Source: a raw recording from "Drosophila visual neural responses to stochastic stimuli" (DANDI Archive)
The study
The authors image neurons of the motion-detection circuit in the optic lobe of living fruit flies viewing visual stimuli, and alter ion channel expression in single cell types to ask how the timing of inputs bears on the speed tuning of motion detection. Tm3 neurons are excitatory medulla inputs to the direction-selective T4 cells.

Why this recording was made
It is one of many, from several flies, covering controls and Tm3 manipulations; nobody chose it for what it shows, so it may be uneventful. This female carries RNAi against the calcium channel cacophony in Tm3. Single two-photon panel (930 nm): Tm3 axons with GCaMP6f, brighter when calcium rises. What was shown during the clip is not stored; horizontal stripes or uniform flicker are probably stray stimulus light. Excerpt of raw frames 10137-10916 of 11577, 4 averaged per frame: 195 frames, 0 to 59.69 s, about 0.31 s apart, assuming 13 Hz (a header says 3 Hz, taken as an error). Averaging blurs fast events. Light smoothing, fixed contrast; apparently already motion-corrected, so black margins or jumps can occur; bleaching uncorrected. Scale not recorded; view may be rotated or mirrored.

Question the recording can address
How does the fluorescence of these Tm3 axons behave over the minute, where, and is any change local, shared across the field, or due to movement?

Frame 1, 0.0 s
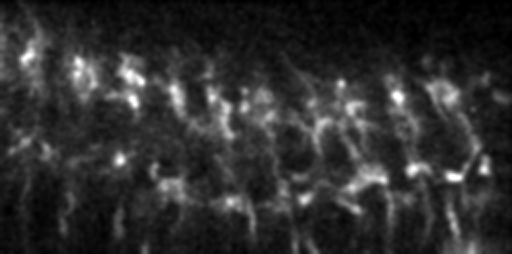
These are Tm3 neurons in the medulla of a living fly, one or more per column, each column serving one point in visual space. Tm3 cells receive lamina input, chiefly from L1, and depolarise when light increases. Their axons run through the medulla, release acetylcholine onto T4 dendrites in layer M10, and continue to the lobula. T4 compares inputs with different timing from neighbouring points, so Tm3 kinetics can affect speed tuning. Voltage-gated calcium channels, including cacophony, the main presynaptic channel at fly synapses, convert depolarisation into calcium entry and can also shape the voltage response. RNAi should reduce cacophony in these cells, though this clip alone cannot show how much, or what differs from controls.

Here the repeated, roughly parallel neurites carry swellings in two strata, joined by thin shafts, with fine processes continuing beyond the lower stratum. The strata are probably separate medulla arbor layers, the lower perhaps the M9/M10 terminals. The swellings outshine the shafts, in the close-up too, but one frame cannot separate raised calcium from more membrane, indicator or better focus. No column stands out as clearly active, so I treat this as the starting level, with the visual stimulus unknown.

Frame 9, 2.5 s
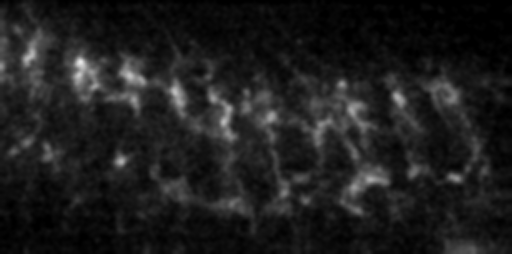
The most likely event here is that excitation drops across the Tm3 population, so calcium falls in every visible column at once. The axons hold nearly steady to 1.5 s and begin to dim at 1.8 s. By 2.5 s the upper arbors have lost roughly a third to a half of their signal, the brightest lower terminals more than half, and the endmost swelling and a process below it about three quarters. The faint light outside the neuropil, probably from the stimulus display, also roughly halves and fluctuates less, so a change in the display is a natural cause.

Most arbors keep their place and outline as they dim, as expected when calcium is extruded from fixed neurites. Loss that is strongest toward the lower side and one end of the row, and a fine process that emerges above the upper stratum, leave room for a small tilt or depth shift. Calcium could also clear faster in those compartments. The dimming cannot be read as an effect of cacophony RNAi.

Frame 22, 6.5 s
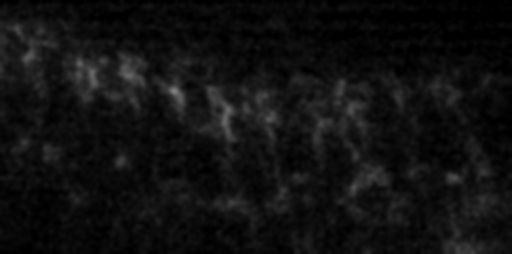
Tm3 axons across the field continue to lose signal together, most simply because calcium keeps falling throughout the population. Both strata dim steeply until about 4 s, then sit close to a plateau until 5.8 s and sink a little further by 6.5 s. Most arbors keep a recognisable outline as they fade, including the looped terminal in the lower stratum. No single column drops out, so this is not one neuron's event. The stray light outside the neuropil stays low and steady meanwhile, as it would under an unchanging display.

The fall has a time constant near one second. Purified GCaMP6f releases calcium with a half-time of about 0.3 s at 20 °C (PMC5138832), so calcium itself must decline more slowly than the indicator alone, probably as excitation wanes. Bleaching seems too slow this late in the recording. Some drift in depth may compete: fine detail shifts by 6.5 s, and the diffuse signal below the terminals at one end of the row persists while the arbors above it fade. The dimming cannot be attributed to cacophony RNAi.

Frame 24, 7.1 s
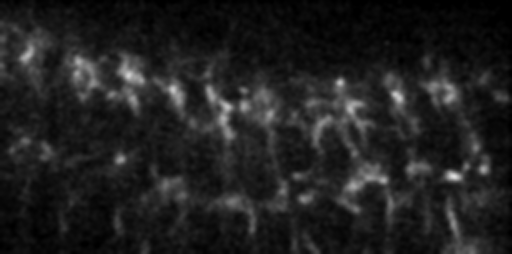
Tm3 arbors regain signal across every visible column in about 0.6 s, most likely because renewed excitation lets calcium into the whole population. Both strata brighten by 6.8 s and again by 7.1 s, reversing roughly half of a decline that took several seconds. No single cell leads, and GCaMP6f is fast enough to follow. The light outside the neuropil rises at 6.8 s, so a change on the screen that excites ON-responsive Tm3 cells is plausible.

The gain is roughly proportional: the upper arbors at one end, the compact terminal below them and the fine process beyond it all reach about three to four times their level at 6.5 s. That is what more calcium in a fixed arbor should do, and it explains why dim branches and processes become distinct again. Upper arbors at the opposite end only about double, and the lower terminals at the near end start first, so a small refocusing may contribute. Neither reading isolates an effect of cacophony RNAi.

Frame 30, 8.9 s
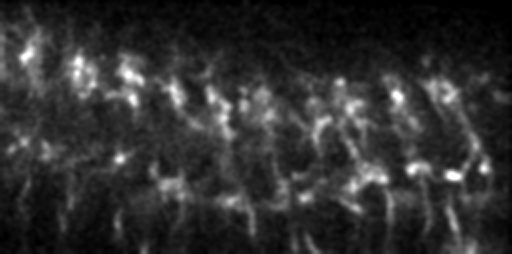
Tm3 arbors across the row keep gaining signal and then hold it, so the recovery is a sustained, shared state rather than a brief transient. Most of the gain comes by about 7.7 s. After that both strata stay bright with only small fluctuations, and no column stands apart.

Most upper arbors, including the ring-shaped one in the close-up, brighten while largely keeping their outlines, which favours raised calcium. Sustained or repeatedly renewed depolarisation could hold calcium up, through residual cacophony or other calcium channels. The light outside the neuropil averages well above its level in the dim period, so the display has probably changed too, and some of the haze between arbors may be that light. The larger part of the haze is more likely out-of-focus Tm3 signal, because it rises far more than the light beyond the tissue.

A small movement may contribute: at one end of the row, a shaft linking an upper arbor to its lower terminals becomes continuous. The plateau does not measure the knockdown.

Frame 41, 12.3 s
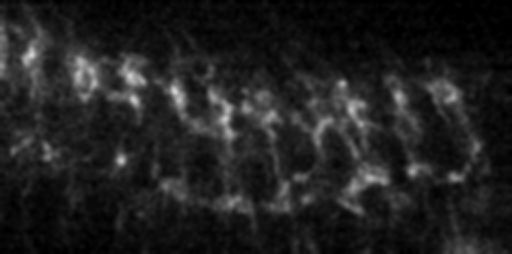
Tm3 arbors hold their elevated signal until about 11.4 s and then lose it together, most likely because excitation falls and calcium drops across the population. Through the plateau both strata only fluctuate. By 12.3 s the upper arbors are down by about a quarter to 40 per cent, the bright compact terminal by about 60 per cent, and the endmost swelling and the process beyond the lower stratum by 70 per cent or more. In the close-up the ring-like arbor and the lower terminals stay in place as they dim.

The light outside the neuropil fluctuates through the plateau, reaching high values between 10.5 and 11.4 s, then drops and steadies from 11.7 s as the arbors fade. A change in the display is therefore the likeliest trigger. The order of loss, lower processes and one end of the row first, resembles the fall near 2 s. It could mean a repeatable tilt of the brain, since fine processes also emerge above the upper stratum, or calcium that clears faster in those compartments.

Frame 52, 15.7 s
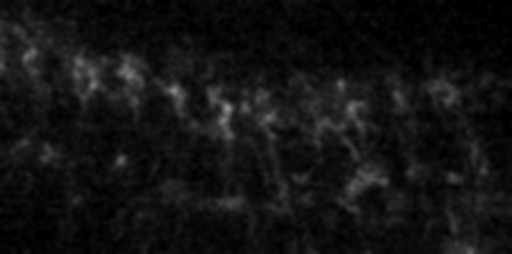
Tm3 arbors lose signal together for over three seconds, most simply because calcium is falling across the whole population while the tissue jitters slightly in depth. The loss is steepest until about 13.5 s, then slower, with little change from 14.2 to 14.5 s. Both strata fade, and the looped lower terminal, the compact spot and the main upper arbors stay recognisable in place. In the close-up the ring-like arbor blurs and partly sharpens again without regaining its signal, so small focus changes do not explain the whole decline. The end shaft and its terminal are partly redrawn, so drift may still contribute.

This resembles the fading from 2.2 to 6.5 s, about 10 s earlier, and the light outside the neuropil is again low and steady. Such a repeat probably reflects alternating stimulus periods, the quieter one withdrawing excitation, though rhythmic body movement could also recur. Two episodes cannot settle this, or isolate the effect of cacophony RNAi.

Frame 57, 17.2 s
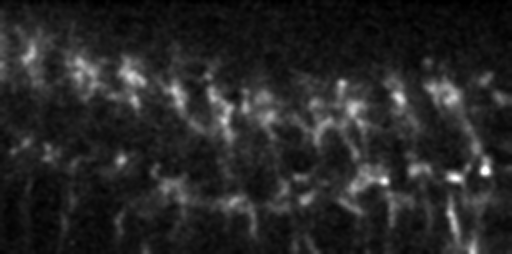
Tm3 arbors recover together again, most simply through a second shared calcium rise that starts slightly earlier at the lower side of one end of the row. They stay dim or fade slightly until 16.3 s. By 16.6 s the endmost swelling doubles and the process beyond the lower stratum nearly does, while most upper arbors gain only about a fifth. Both strata then brighten sharply by 16.9 s, though the light outside the neuropil is at a minimum in that frame, so stray light is not the cause. They rise further by 17.2 s as that light jumps. In the close-up, the ring-like arbor and lower terminals largely keep their outlines through this gain.

The early lead could mean that the tissue moves back in depth first, or that those terminals respond first. This rise comes about 10 s after the one near 7 s, and the two falls were similarly spaced. Such regularity favours a repeating drive, perhaps a display that excites ON-responsive Tm3 cells, though rhythmic movement remains possible. Residual cacophony or other calcium channels could carry the entry; the knockdown's effect remains unknown.

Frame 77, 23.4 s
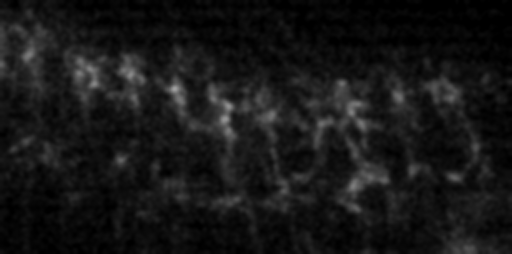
Tm3 axons raise their signal together, hold it for several seconds and then lose it quickly, probably because a shared excitatory drive ends. The rise is not smooth: it stalls at 17.5 s, when lower terminals at one end lose up to a third of their signal for one frame and the light outside the neuropil is at a minimum, then resumes by 17.8 s as that light returns. Through the plateau, lasting until 21.5 s, frames with more light tend to show brighter arbors. Terminals gain more than the added light itself, as expected if calcium follows a changing display. Both strata then lose much of their signal by 22.5 s and more by 23.4 s. The ring-like arbor, its shaft and the looped lower terminal largely keep their outlines through the first drop.

The endmost swelling and processes beyond the lower stratum nearly vanish while neighbouring terminals only dim, so a small tilt or faster local calcium clearance is superimposed.

This third fall follows the previous one by about 10 s, with bright and dim phases each lasting roughly five. Alternating periods of changing and steady display are the best guess, though rhythmic movement could contribute. If calcium is involved, knockdown leaves some modulation intact, but its effect cannot be measured without controls.

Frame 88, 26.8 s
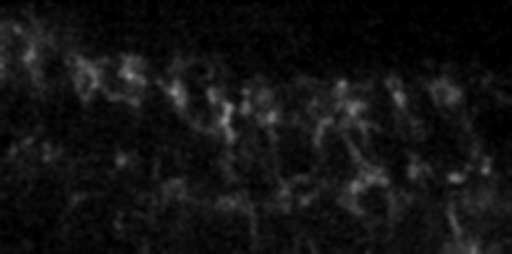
Tm3 arbors stay in the shared low-signal phase and fade a little further until about 26.2 s, probably as calcium settles toward a lower level after excitation falls. The decline is slow and interrupted by small focus shifts, and the looped lower terminal and main upper arbors keep their positions throughout.

By 26.8 s the endmost swelling and a fine process beyond the lower stratum become distinct and nearby terminals sharpen, while many other arbors remain faint. The compact terminal gains over half and the endmost swelling almost doubles in one frame. The light outside the neuropil is at its lowest then and the haze between arbors does not rise, so added stray light cannot explain the gain.

This repeats the early lead at 16.6 s about 10 s later, again before any strong field-wide brightening. Either a small movement recurs with the cycle, or calcium rises first in the terminals at this end of the row. One plane cannot separate the two.

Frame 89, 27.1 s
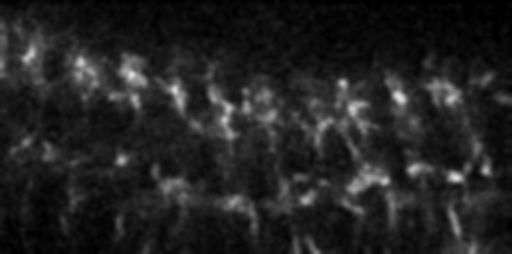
Tm3 arbors across the row brighten together within one 0.3 s step, most likely because calcium rises in the whole population. The gain is nearly proportional: upper arbors at both ends, the compact terminal and the fine processes beyond the lower stratum all roughly double between 26.8 and 27.1 s. In the close-up, the rounded lower terminal and an upper swelling gain strongly in place with little change of outline, and GCaMP6f is fast enough to follow a sudden excitation.

A small movement may contribute. The looped lower terminal becomes a bar, its neighbour turns into an arch, and the upper arbor that had just resolved into a ring at the opposite end loses that outline. The lower terminals at one end had also begun to rise one frame earlier.

This third rise follows those near 7 and 17 s by about 10 s each, and the light outside the neuropil again jumps with it. A periodic drive from the display is therefore well supported, with stimulus-locked movement possibly added. If calcium is rising, the knockdown spares some entry, by an unknown amount.

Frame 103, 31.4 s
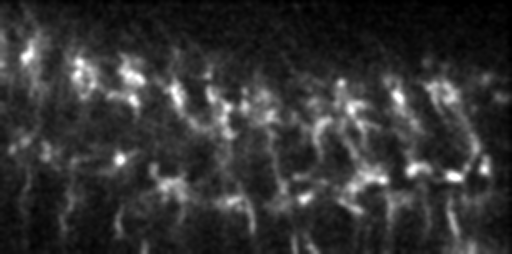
Tm3 arbors complete their third shared rise and hold it, probably because repeated excitation keeps calcium entry in balance with extrusion. Most of the field-wide gain is over by 28.0 s. After that both strata stay high, dip by about a fifth near 28.6 s and recover, and no column drops out. In the close-up, the compact lower terminal keeps brightening until about 29.8 s in a nearly fixed outline, and the neighbouring upper swellings also gain, which favours calcium there. Small focus changes may add detail: the shaft at one end joins its terminal, and processes beyond the lower stratum weaken near 30.8 s before sharpening again.

The light outside the neuropil is about twice its low-phase average here and fluctuates several times more, and the dip comes in a dim frame, so the high phase probably contains a flickering or moving pattern. Tm3 keeps a steady component of only about 10 to 20 per cent of its transient response to light (PMC5737883), and GCaMP6f decays too fast to hold such a plateau alone. A changing pattern is therefore a better guess than a simple bright step. The effect of the knockdown remains unmeasured.

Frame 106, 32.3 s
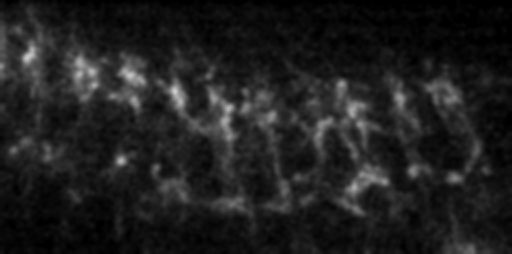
Tm3 arbors enter a fourth shared fall, probably because excitation drops and calcium is cleared while the tissue shifts in depth. By 31.7 s the endmost swelling and the processes beyond the lower stratum are already weakening, while the main terminals stay bright. Most of the row then dims by 32.0 s and further by 32.3 s. In the close-up, the arched terminal, its rounded neighbour and the upper swelling fade largely in place, as expected for falling calcium, and the speed suits GCaMP6f decay.

The loss is uneven, though: shafts and the looped terminal mid-row, and upper arbors at the opposite end, keep more signal, whereas the lower processes nearly vanish. With their earlier start, this fits a tilt out of focus, although thin processes could also clear calcium faster.

Falls now begin near 2, 12, 22 and 32 s, so the cycle is regular enough to favour a programmed stimulus over spontaneous movement. Movement locked to that stimulus could still produce much of the change.

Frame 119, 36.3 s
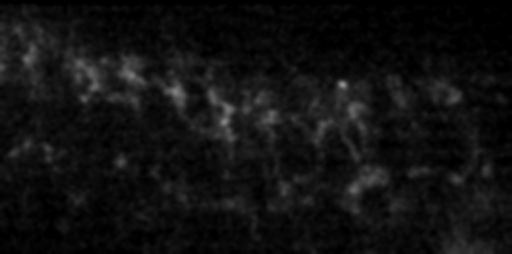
Tm3 arbors settle into a fourth low phase, most simply because calcium drains from the whole population towards a lower level while focus wavers. Both strata lose signal fastest until about 33.5 s, hold nearly steady to 34.5 s, then fade a little further. In the close-up, the compact lower spot and the neighbouring upper arbor dim while staying in place and keeping their outlines, as expected if calcium falls. Since GCaMP6f decays faster than this, the slow tail probably reflects calcium or excitation declining gradually, or drift.

The lower stratum fades more than the upper arbors mid-row. Its terminals may have larger calcium swings, but a tilt would do the same.

At 36.3 s a small swelling atop one mid-row arbor brightens while its neighbours stay dim. This could be a local calcium rise, but the endmost swelling also grows more distinct, so refocusing is at least as likely, beginning near its expected point in the cycle. One frame cannot decide.

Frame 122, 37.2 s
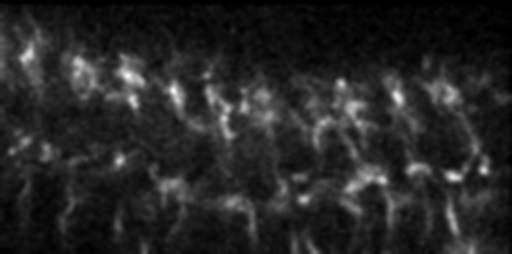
Tm3 arbors across the row enter a fourth shared rise, probably as the tissue refocuses and calcium then climbs in the whole population. At 36.6 s most arbors are still dim, but they are already being redrawn: the flat terminal in the close-up shortens and begins to curve, and a small spot appears on the looped terminal. By 36.9 s both strata brighten and processes beyond the lower stratum return, so movement contributes here. The step to 37.2 s is better evidence for calcium, because the arched and looped terminals and the elongated upper swelling gain strongly with nearly fixed outlines. Upper arbors at the opposite end also brighten clearly.

The small swelling that stood out at 36.3 s does not lead its arbor into this rise; it fades slightly first, so a sustained local calcium event is unlikely.

Rises near 7, 17, 27 and 37 s strengthen the case for a programmed drive, but stimulus-locked movement remains possible and the knockdown's effect unmeasured.

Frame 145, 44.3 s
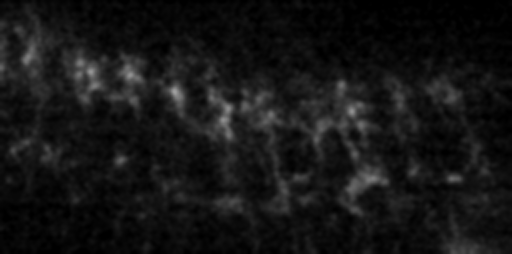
Tm3 arbors complete their fourth shared rise, hold it for over three seconds and then fall together, best explained by calcium entry that is sustained and then withdrawn across the population. In the close-up, the arched terminal, its rounded neighbour and the elongated upper swelling brighten by 38.5 s and stay high to 41.8 s. Fine processes below them come and go meanwhile, so small focus changes alone do not set terminal brightness.

By 43.1 s, the arch, the upper ring and its shaft are much dimmer but still recognisable, as expected for falling calcium. The lower terminals lose much of their excess over the mid-row shafts, perhaps because calcium swings are larger at presynaptic sites. Movement also contributes: the endmost swelling and lower processes nearly vanish, and by 44.3 s the arch shrinks to a spot.

The fall begins after 41.8 s, as the 10 s cycle predicts. This strengthens the case for periodic drive, but does not identify it or measure the knockdown.

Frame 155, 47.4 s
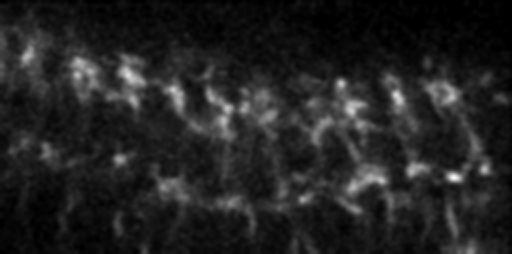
Tm3 arbors finish their fifth low phase and rise together again, most simply as calcium enters across the population, with a small focus shift possible at the onset. Signal bottoms near 45.2 s, then wavers without lasting recovery until 46.5 s. The small arched terminal, shrunken to a spot at 44.3 s, reappears while still dim, so some of its reshaping is probably movement.

By 46.8 s the endmost swelling and the processes beyond the lower stratum return as many arbors brighten modestly. The larger gain comes by 47.1 s and holds to 47.4 s: in the close-up, the compact and arched terminals, the elongated upper swelling and the ring brighten strongly with similar outlines. Mid-row shafts gain too, by about 60 per cent between 46.8 and 47.4 s, against about 85 to 100 per cent in the compact and arched terminals. The difference could mean somewhat larger calcium swings in the swellings, or a tilt.

The rise arrives on the 10 s schedule, again led by the same end of the row. A programmed drive is likely, but calcium and any stimulus-locked movement remain entangled, and the knockdown's effect unmeasured.

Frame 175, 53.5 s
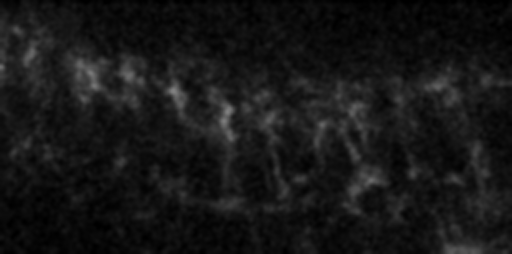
Tm3 arbors build a fifth shared plateau and then lose it together, best explained by calcium entry that is sustained for several seconds and then withdrawn across the population. The rise pauses until 47.7 s and jumps by 48.0 s as the light outside the neuropil jumps. In the close-up, the compact and arched terminals stay bright to about 52.0 s with nearly fixed outlines.

This fall differs from earlier ones. From 52.6 to 53.5 s that outside light stays bright and steady, at or above its plateau average, instead of halving, yet Tm3 signal falls on its usual course. Tm3 activity therefore seems to follow the end of a changing pattern rather than darkness, as expected of a cell that responds mainly to transients.

By 52.6 s both strata are much dimmer, yet the arch, the compact terminal and the ring keep their shapes, favouring falling calcium. The lower processes and endmost swelling nearly vanish first, and by 53.5 s the arch is reduced to a spot and the ring is lost, so a small tilt may be added. The fall again follows the 10 s cycle. The knockdown's effect remains unresolved.

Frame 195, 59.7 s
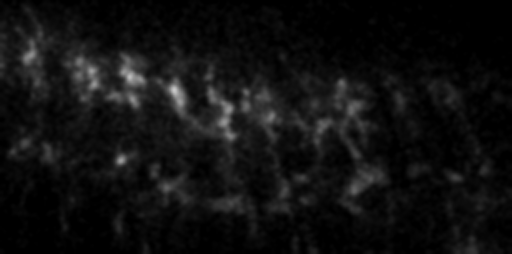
Tm3 arbors enter a new state when the display apparently switches off. Between 53.5 and 53.8 s the light outside the neuropil drops to almost nothing within one frame, lower than at any earlier moment, and stays there without fluctuating. The haze and all arbors dim in the same frame, partly by losing that added light.

The row then divides. Over about 1.5 s, upper arbors through roughly two thirds of the row brighten again, and at the far end they reach about half to 60 per cent of their earlier plateaus and hold. In the close-up, the compact lower terminal more than doubles in place and the elongated upper swelling brightens too. At the end with the diffuse patch, upper arbors sink further, to less than half of their usual low-phase signal, and stay dim. No shared rise follows near 57 s.

Tonic calcium may return in the dark in part of the population, with input or adaptation differing between columns. The tissue also shifts along the columns from about 54.2 to 56.3 s, so a tilt out of focus could dim one end. It largely shifts back by 57.8 s without the end recovering, which weakens that reading but does not exclude a change in depth. The knockdown's effect remains unresolved.

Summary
Tm3 neurons relay ON signals to T4: depolarisation opens voltage-gated calcium channels in their axons, and calcium entry drives acetylcholine release. Here a row of Tm3 arbors, in two strata probably belonging to different medulla layers, gained and lost GCaMP6f signal together. Falls began near 2, 12, 22, 32, 42 and 52 s. Rises came near 7, 17, 27, 37 and 47 s, so high and low phases each lasted roughly five seconds. Low phases kept about 20 to 50 per cent of the plateau signal, and the plateaus did not bleach.

Stray light outside the neuropil, probably from the display, was brighter and fluctuating in high phases and dimmer and steady in the first five low phases. At 53.8 s it vanished within one frame, so the display apparently switched off. The row then divided: arbors through about two thirds of it partly recovered by 55.4 s, while those at one end sank further and stayed dim.

GCaMP6f decays too fast to hold these plateaus alone, so repeated calcium entry probably sustained them. If so, the knockdown left some entry intact, through residual cacophony or other channels.

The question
The movie answers most of it. The main changes are shared across columns and both strata: signal is high at 0 and 37.2 s and low at 26.8 s. They follow a programmed stimulus. Another fly, with a different Tm3 knockdown, recorded over the same raw frames, rose and fell in step with this one and lost its stray light at the same frame within about 0.3 s. Spontaneous movement cannot explain that agreement. No convincing single-column event occurred; the small swelling at 36.3 s did not lead a sustained rise. The one lasting regional difference came after the display went dark.

Calcium is the best explanation, because arbors and fine processes gain together in place, nearly twofold from 26.8 to 27.1 s, and plateaus were equally bright at different sideways positions of the tissue. Stimulus-locked tilt may still add to changes in the lower processes and endmost swelling, and a single plane cannot apportion it. One fly cannot reveal the RNAi effect.

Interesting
1. The sixth fall, from 52 s, ran its usual course while stray light stayed bright and steady. Tm3 calcium therefore seems to follow a changing pattern rather than mean brightness, in keeping with a small steady component in Tm3 light responses (PMC5737883). I am fairly confident. Stimulus logs would test it.

2. Lower processes and terminals at one end led both rises and falls, by up to a few tenths of a second, in every cycle (16.6, 26.8 and 31.7 s, for example). They may handle calcium faster, receive the stimulus earlier, or tilt through focus. I am confident of the order but not its cause. A calcium-insensitive red marker in Tm3 with fast volumetric imaging would separate these.

3. After the display went dark, signal returned in only part of the row. Tonic calcium may differ between columns, or one end may have moved in depth. My confidence in calcium is low, since the tissue shifted along the columns at the same time. Longer dark recordings with a red marker, in control and knockdown flies, would test this and any role of cacophony.

